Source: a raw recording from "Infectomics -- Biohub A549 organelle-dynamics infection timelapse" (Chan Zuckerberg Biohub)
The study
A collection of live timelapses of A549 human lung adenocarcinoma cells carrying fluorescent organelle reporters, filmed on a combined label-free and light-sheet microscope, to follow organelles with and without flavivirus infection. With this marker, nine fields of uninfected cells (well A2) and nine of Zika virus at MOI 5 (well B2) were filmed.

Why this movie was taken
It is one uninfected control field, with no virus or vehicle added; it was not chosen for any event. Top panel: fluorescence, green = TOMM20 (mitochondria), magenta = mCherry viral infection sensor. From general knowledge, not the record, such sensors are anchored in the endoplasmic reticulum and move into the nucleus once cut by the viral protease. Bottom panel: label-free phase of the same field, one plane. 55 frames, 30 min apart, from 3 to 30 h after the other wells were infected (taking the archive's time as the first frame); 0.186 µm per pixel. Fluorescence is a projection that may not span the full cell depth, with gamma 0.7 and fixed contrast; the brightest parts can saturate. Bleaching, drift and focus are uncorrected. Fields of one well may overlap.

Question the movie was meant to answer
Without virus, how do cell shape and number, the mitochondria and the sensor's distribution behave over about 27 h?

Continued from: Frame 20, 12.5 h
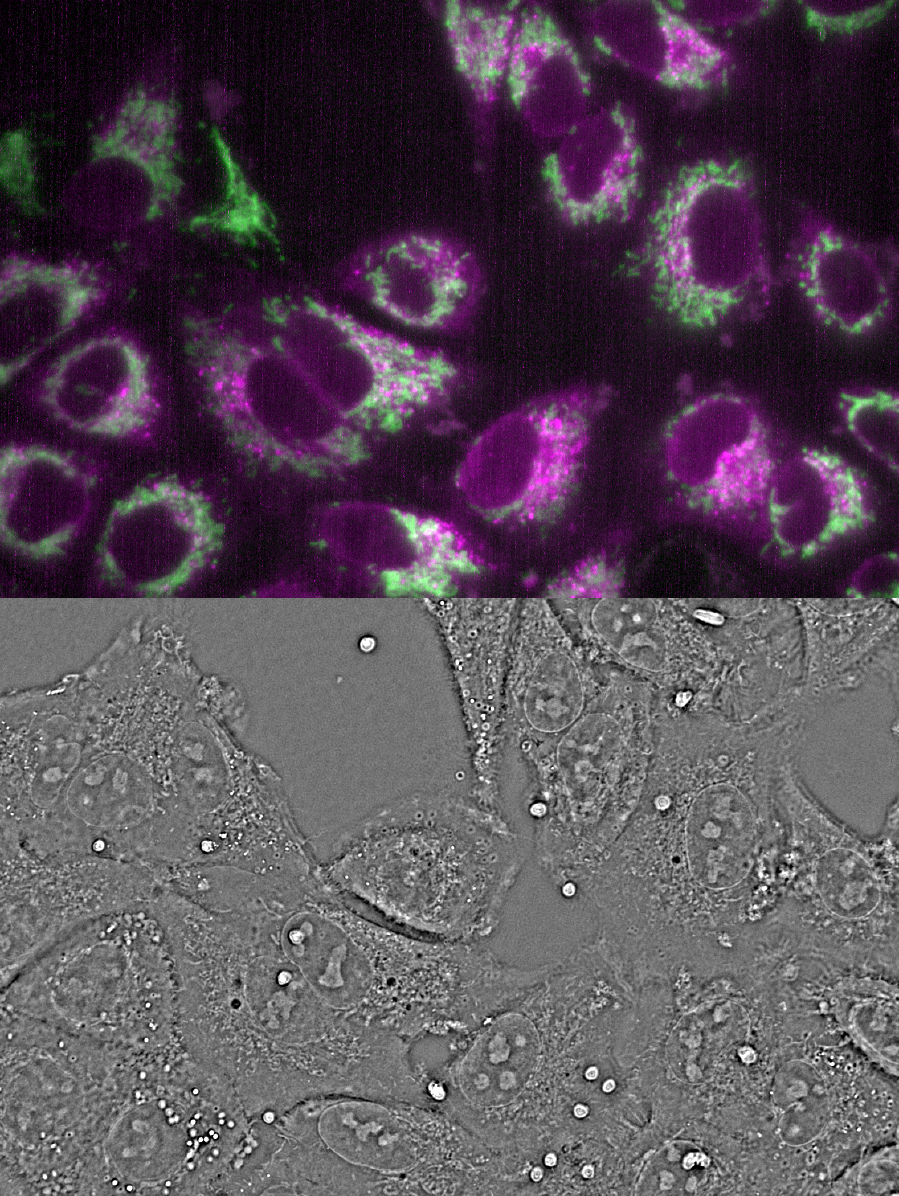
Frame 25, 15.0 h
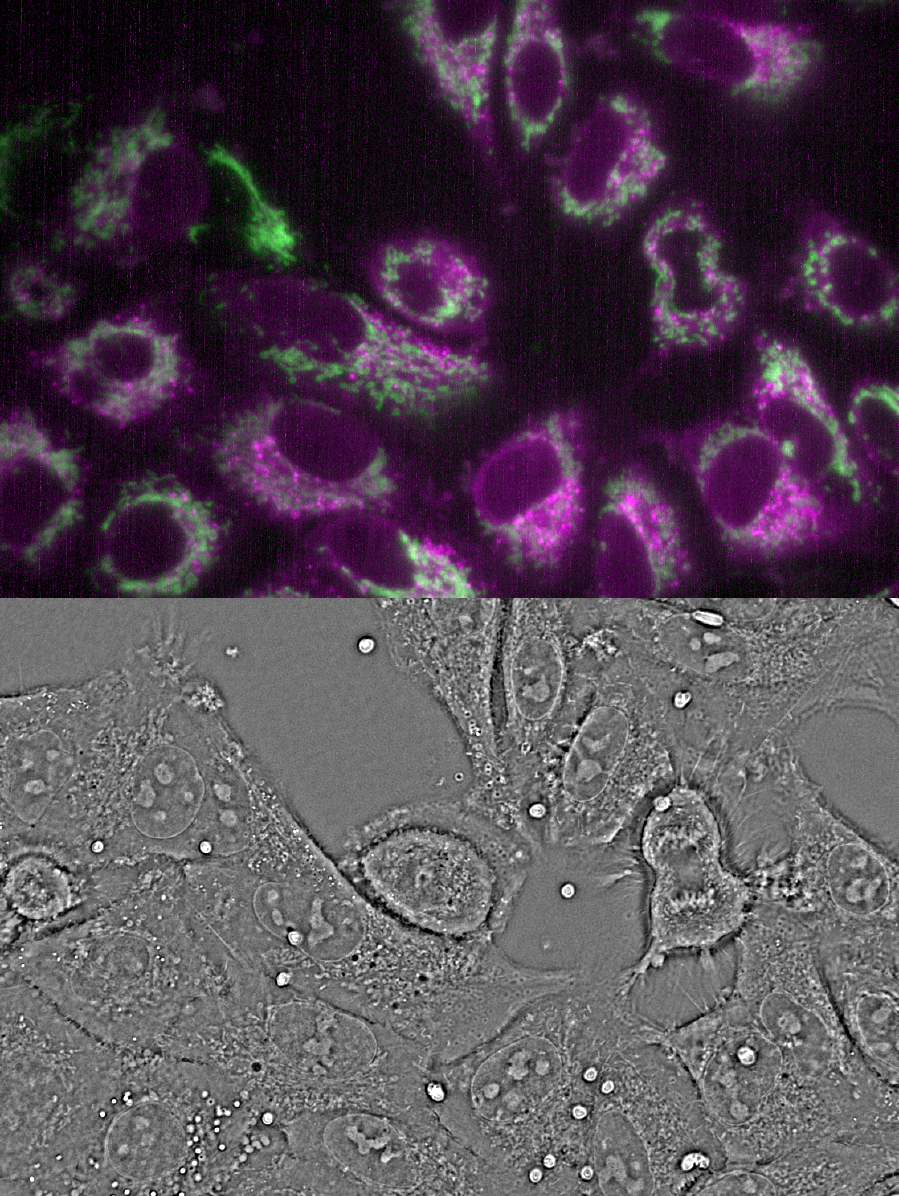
The tall right-hand cell is dividing, and this time cleavage itself is caught. At 14.0 h its nucleus is intact; by 14.5 h the nuclear outline has gone while the cell is still flat, and sensor puncta lie in a cavity ringed by mitochondria, fitting envelope breakdown. By 15.0 h it has rounded on retraction fibres and pinched into two lobes, each with a dense band that is probably separating chromosomes. Short mitochondria line both lobes' cortex, apparently excluded from the spindle and chromosome region, so each daughter inherits a share. Its rounding enlarges the open gap.

At the left edge, a cell drew in its margin by 14.5 h and is round at 15.0 h, probably entering mitosis, though no plate is visible.

The two cells whose nuclei were pressed together have separated, each keeping its own nucleus and mitochondria. That supports crowding over fusion. The upper one extends a tapered front into the gap, its mitochondria drawn out behind it. Interphase cells show no sensor switch.

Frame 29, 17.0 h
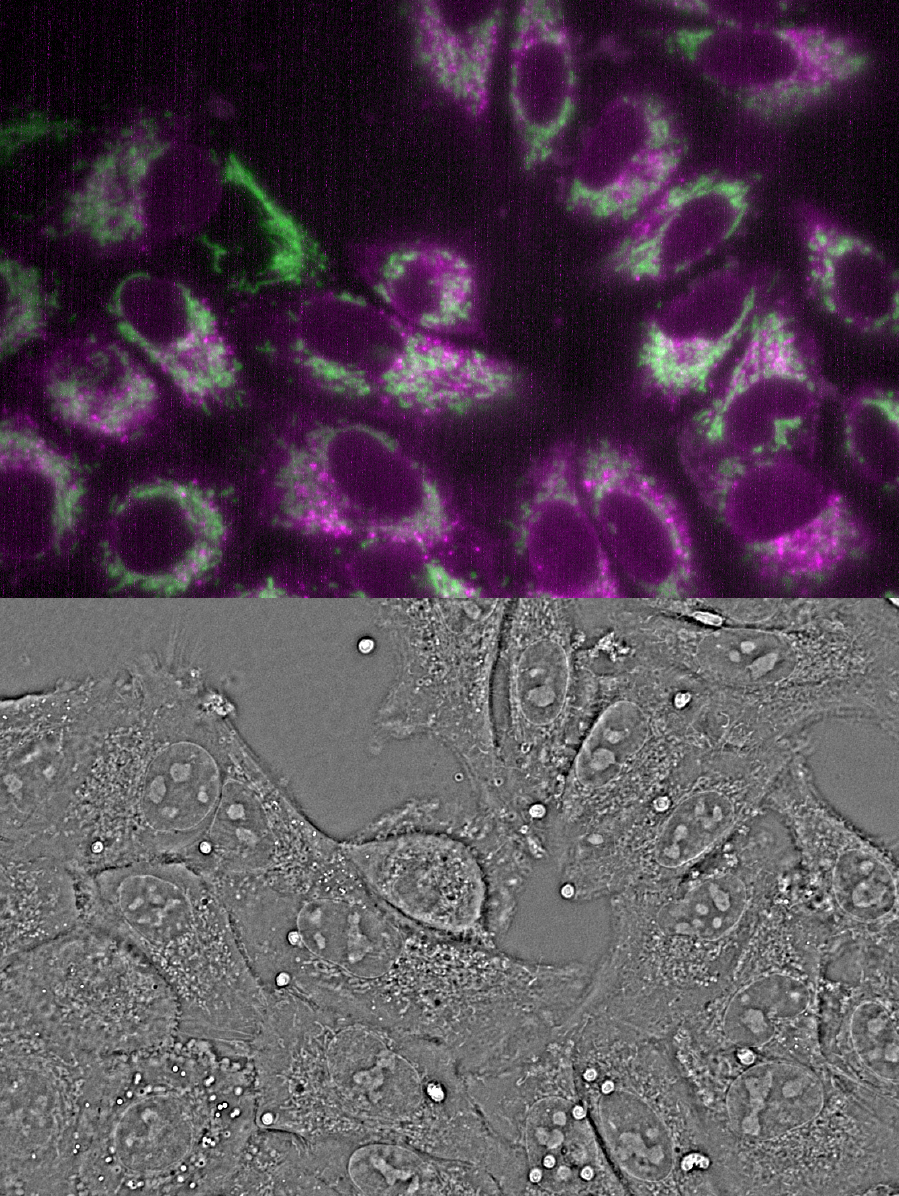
The tall right-hand cell has finished cleavage. By 15.5 h two bodies have parted, with a thin strand spanning the cleft between them, and by 16.0 h the daughters have flattened and largely filled it. A strand still crosses the cleft at 16.0 h; it could be an intercellular bridge, so final abscission is not shown. Their mitochondria, short pieces during cleavage, already mass beside the nuclei at 15.5 h and lengthen into filaments by 16.0 h, fitting renewed fusion and rebuilt interphase microtubules. Both nuclei hold diffuse sensor within an hour of cleavage, showing again that nuclear signal can return without virus.

The rounded left-edge cell flattened by 15.5 h and migrated inward, its mitochondria ending on one side of the nucleus. A second cell appears at the edge by 17.0 h; it could be a sister, but division there was not seen. The cell below has drawn in and thickened, its nuclear outline hard to see; crowding or early mitotic rounding could explain this.

The open gap shrinks as neighbours advance. The tapered cell's old lower neighbour and a cell that moved up from the lower edge are pressed nucleus to nucleus, with a sharp boundary between them. The tapered cell itself lies further right, on its own. No sensor switch is evident.

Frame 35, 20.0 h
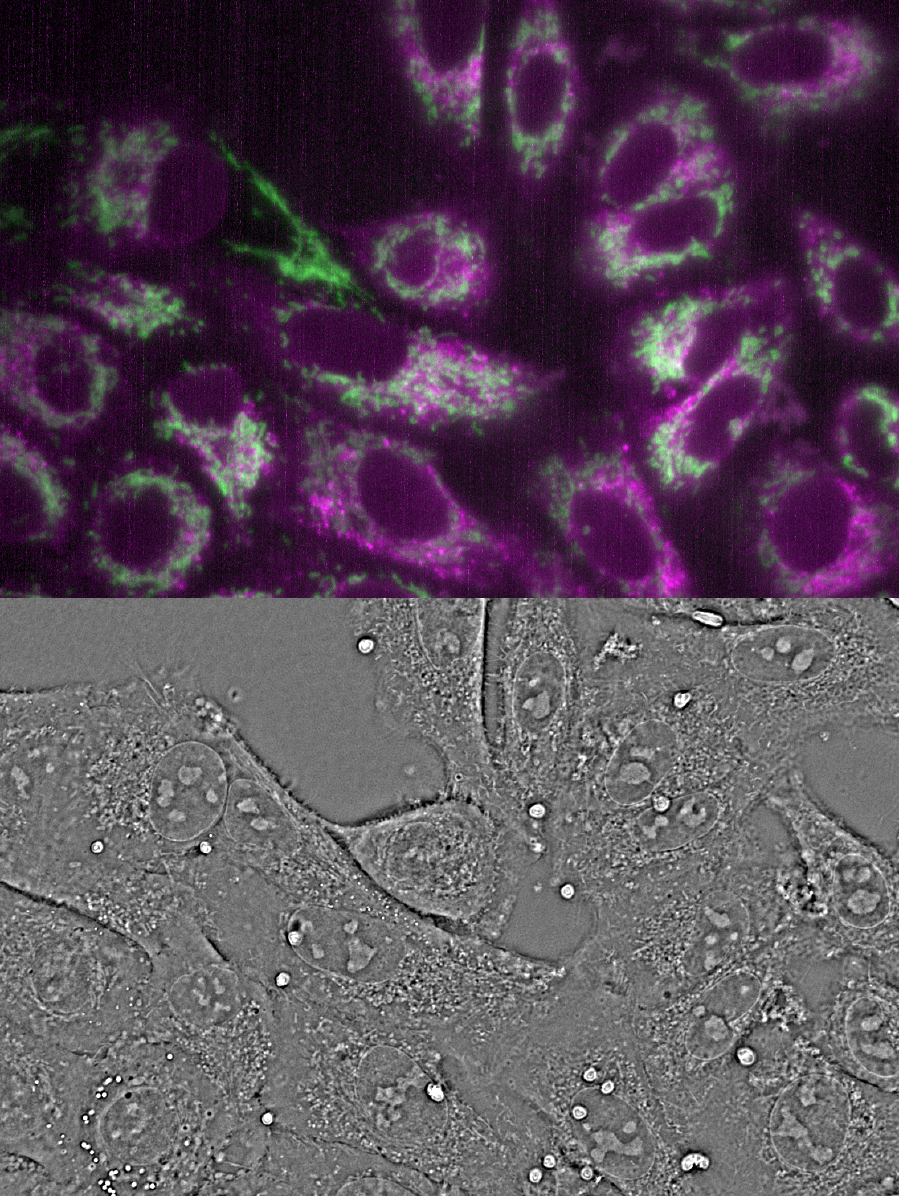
The culture spends this interval in interphase migration and rearrangement, with no division or death visible. The thickened left-hand cell flattened instead of dividing: a nucleus is discernible by 20.0 h, and mitochondria that overlay it now ring it, so it was not in mitosis at 17.0 h and crowding is the likelier cause of its shape. An adjoining cell migrated past it toward the droplet-bearing cell's flank with its mitochondria massed ahead of the nucleus, on the advancing side, while a left-edge cell sent a mitochondria-bearing front into the space it left.

The pair of cells pressed nucleus to nucleus near the lower edge parted, one leaving below by 18.5 h, a loss from view and not from the population. On the right, cells draw together in pairs. Their nuclei turn and lengthen as mitochondria collect along the lower pair's shared side, probably through contact forces and microtubule repositioning.

In the lower-left cell, refractile droplets, possibly lipid, gather to one side of the nucleus while its mitochondrial ring persists. The TOMM20-rich, sensor-poor cell stretches, drawing its mitochondria into long strands. No nucleus shows a sensor switch.

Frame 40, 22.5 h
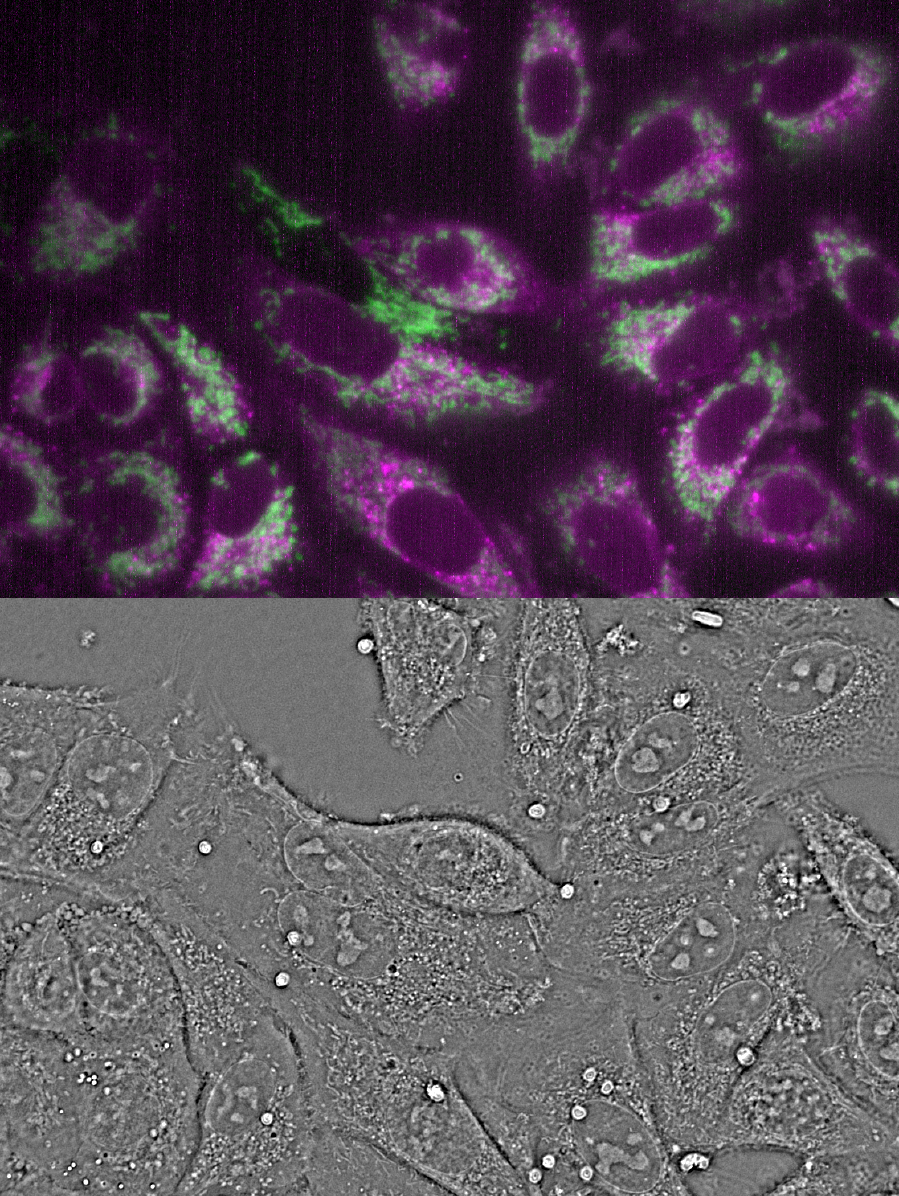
Two more cells have divided, so proliferation has resumed after the quiet interval. The left-hand cell next to the droplet-bearing cell was flat at 21.0 h, round with scattered mitochondria at 21.5 h and split by 22.0 h. It is the cell that had thickened at 17.0 h and reflattened, so that episode came hours before mitosis. By 22.5 h its daughters lie nucleus to nucleus, with mitochondria gathered in crescents away from the shared boundary. The lower right cell, the tapered cell of the first frame, drew in by 21.5 h, with chromosome-like densities at its centre, and was two bodies by 22.0 h. The daughter still in view has flattened, with diffuse sensor already back over its nucleus.

At the top edge, a cell thinned and withdrew its long tail, was rounded at 21.5 h, then spread back on retraction fibres. Tail release could explain this; mitosis is possible, but the cell is cut off.

The central gap has closed as the formerly compact-looking cell beside it stretched into a spindle. The nucleus of the TOMM20-rich cell advanced, and its long mitochondrial strand separated into two groups flanking it, probably rearranged by motors or squeezing. No interphase nucleus shows a sensor switch.

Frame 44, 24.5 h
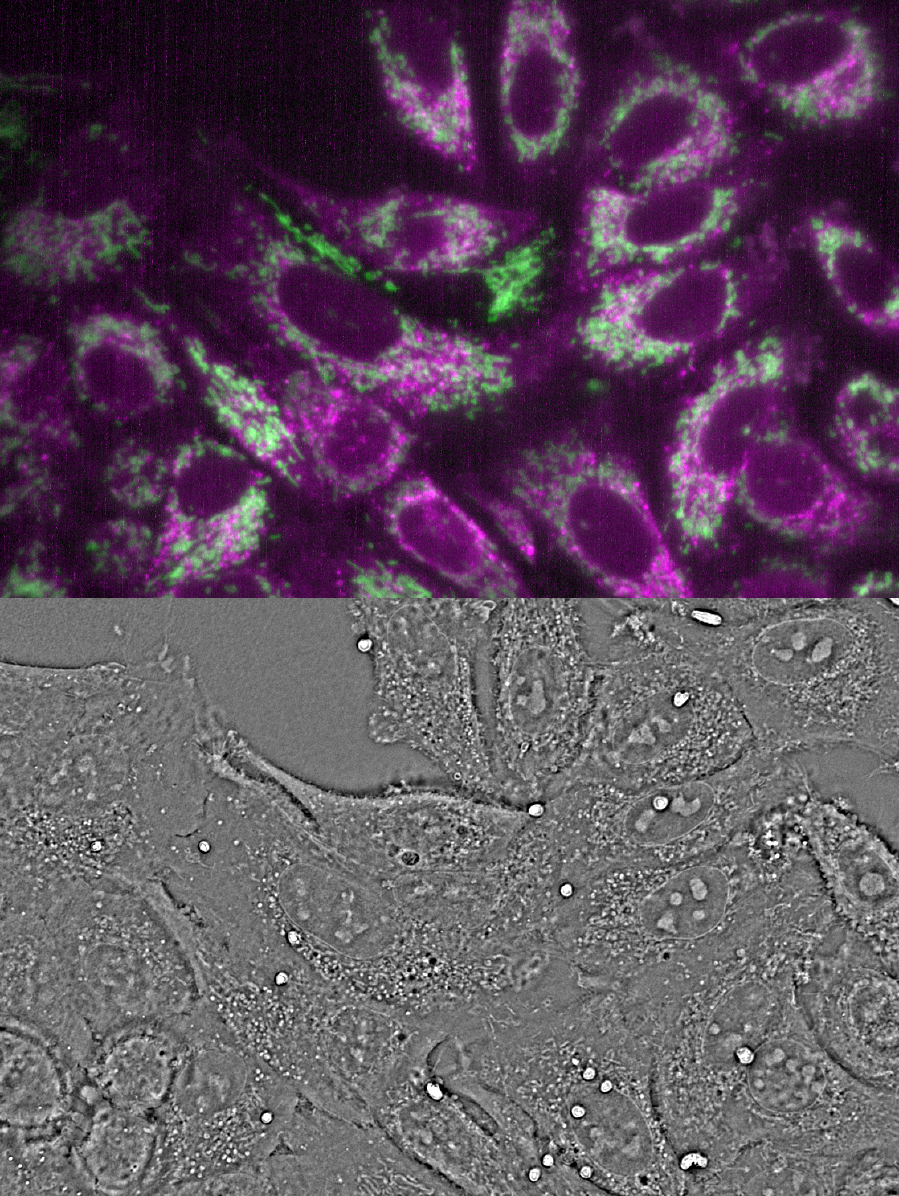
Proliferation continues, with a mitosis near the lower margin caught just before cleavage. The large sensor-bearing cell was flat at 22.5 h. By 23.0 h it had thickened into a spindle shape, and its sensor puncta flanked a dark zone that is probably the chromosome plate, suggesting vesicles gathered near the spindle poles. By 23.5 h it was two round daughters; by 24.0 h both were respreading, with diffuse sensor back over their nuclei, again without virus.

The droplet-bearing cell rounded by 24.0 h and is two bodies at 24.5 h, so its earlier lipid-like load did not prevent division. Its left-edge neighbour has also rounded, possibly entering mitosis. At lower right, the earlier daughter's nucleus holds many small nucleoli, which could reflect nucleolar reassembly in early G1.

The TOMM20-rich cell's nucleus keeps advancing between its two mitochondrial groups, the leading group moving ahead and the trailing one drawn into strands. The top-edge cell has extended downward alongside its neighbour. No sister is visible, but one could lie beyond the edge, so its rounding at 21.5 h may have been tail release or division. No interphase nucleus shows a sensor switch.

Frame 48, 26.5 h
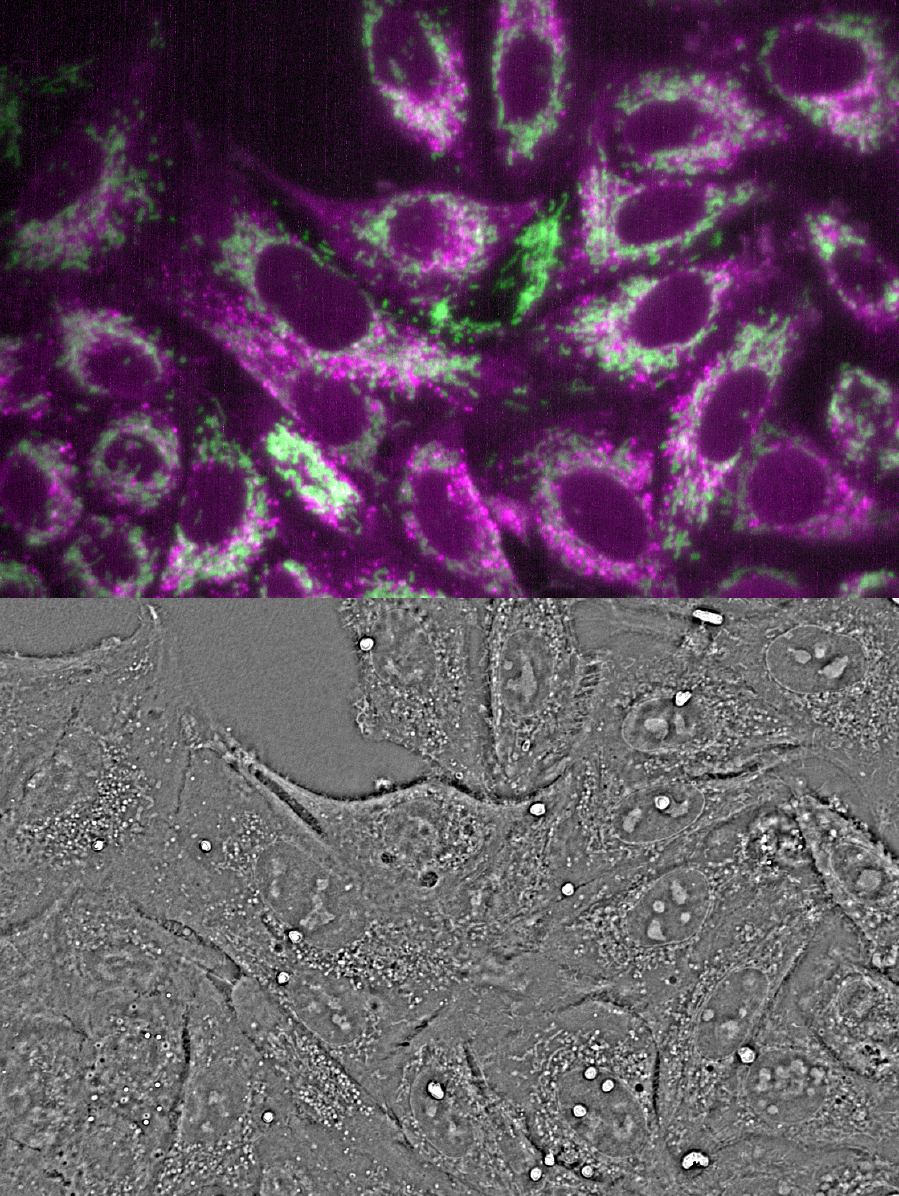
The lower-left divisions are resolving into interphase while the rest of the sheet keeps migrating. By 25.5 h the droplet-bearing cell's daughters have respread. Droplets lie over both at 25.0 h, more in the upper, so the load was probably inherited, though unequally. By 26.5 h mitochondria encircle and partly overlie the upper daughter's nucleus. Their rounded left-edge neighbour has also flattened around a sensor-bearing nucleus, but no sister is identifiable and division remains unproven. A cell cut off by the lower edge shows a domed, rounded margin at 25.5 h only, possibly another mitosis.

The advancing TOMM20-rich cell draws its trailing mitochondrial strand up behind its nucleus from 25.0 h, and short filaments link it to the leading group beneath. This suggests rear retraction carrying mitochondria along, with motors probably helping. The other TOMM20-rich cell narrows and slides inward, its mitochondria packed over the nuclear region. It brightens by about 40%, against about 10% across the rest of the field, so packing and thickening are the likely cause.

The two overlapping nuclei at right have separated. Of the newest lower daughters, the lower one's nuclear sensor signal fell by about a third between 24.5 and 25.0 h, then held nearly steady; the upper one's was already level. Flattening of a rounded cell could cause this as well as relaxation of the sensor. No nucleus shows a sensor switch.

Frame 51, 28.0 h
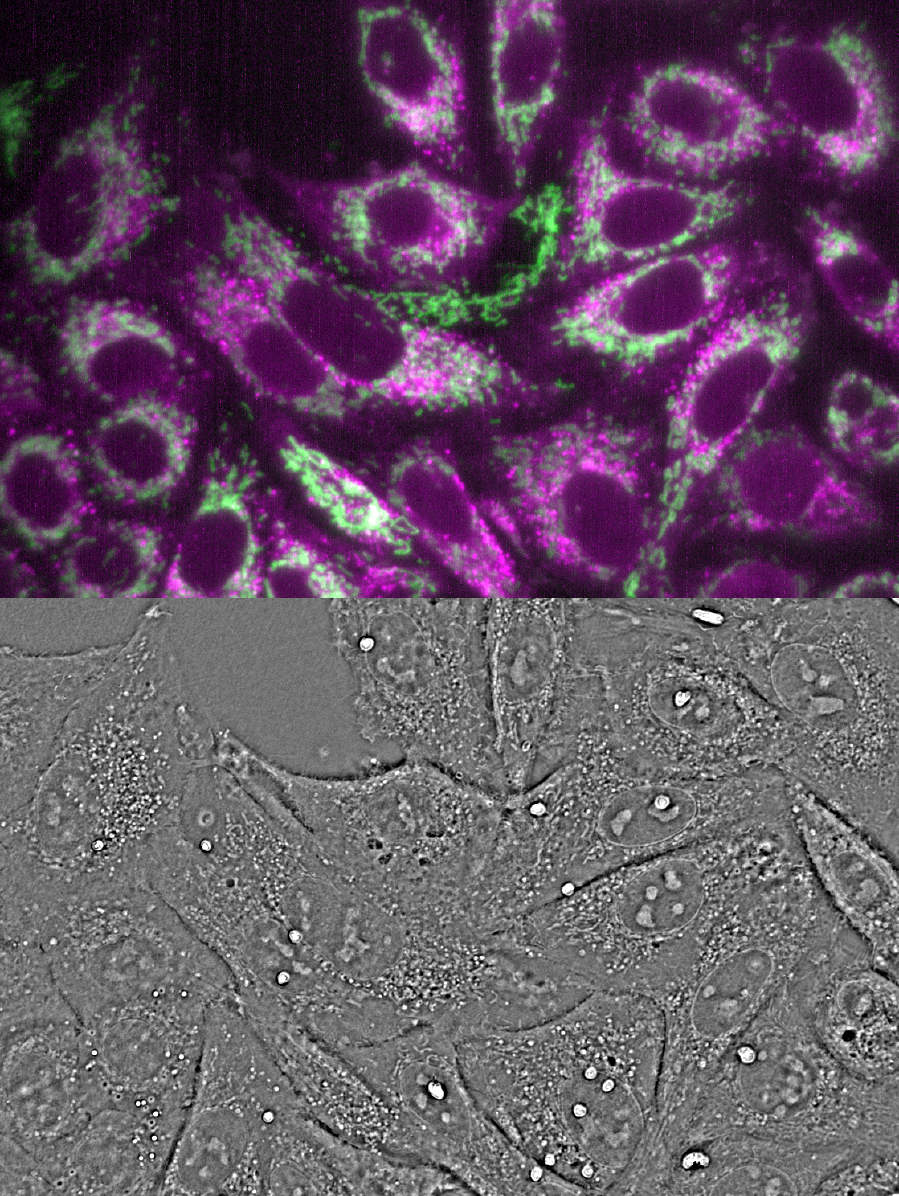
The sheet keeps rearranging in interphase, with no division or death visible. Two central nuclei slide past each other, the larger moving down and right and the smaller up and left, until they lie flattened along a shared face by 28.0 h. A sensor-bearing line, probably nuclear envelope and ER, separates them. The smaller nucleus belongs to the upper of the lower-margin daughters born at 23.5 h, and it carries its own fainter mitochondrial patch. The two nuclei thus began in different cells, so this is not one binucleate cell, and crowded overlap is likelier than fusion.

In the sensor-poor, TOMM20-rich cell, the two mitochondrial groups lengthen and meet in an almost continuous crescent by 28.0 h. Motor transport could do this; whether the groups fused is unresolved. The narrow TOMM20-rich cell stretches out and its dense mass loosens into filaments and loops, yet its mitochondria stay almost as bright. Loosening alone has not undone the earlier brightening, so thickness remains a likely cause but is not proven.

Mitochondria clear from over the droplet-bearing daughter's nucleus into a ring, as respreading flattens it. Nuclear sensor stays diffuse, without a switch.

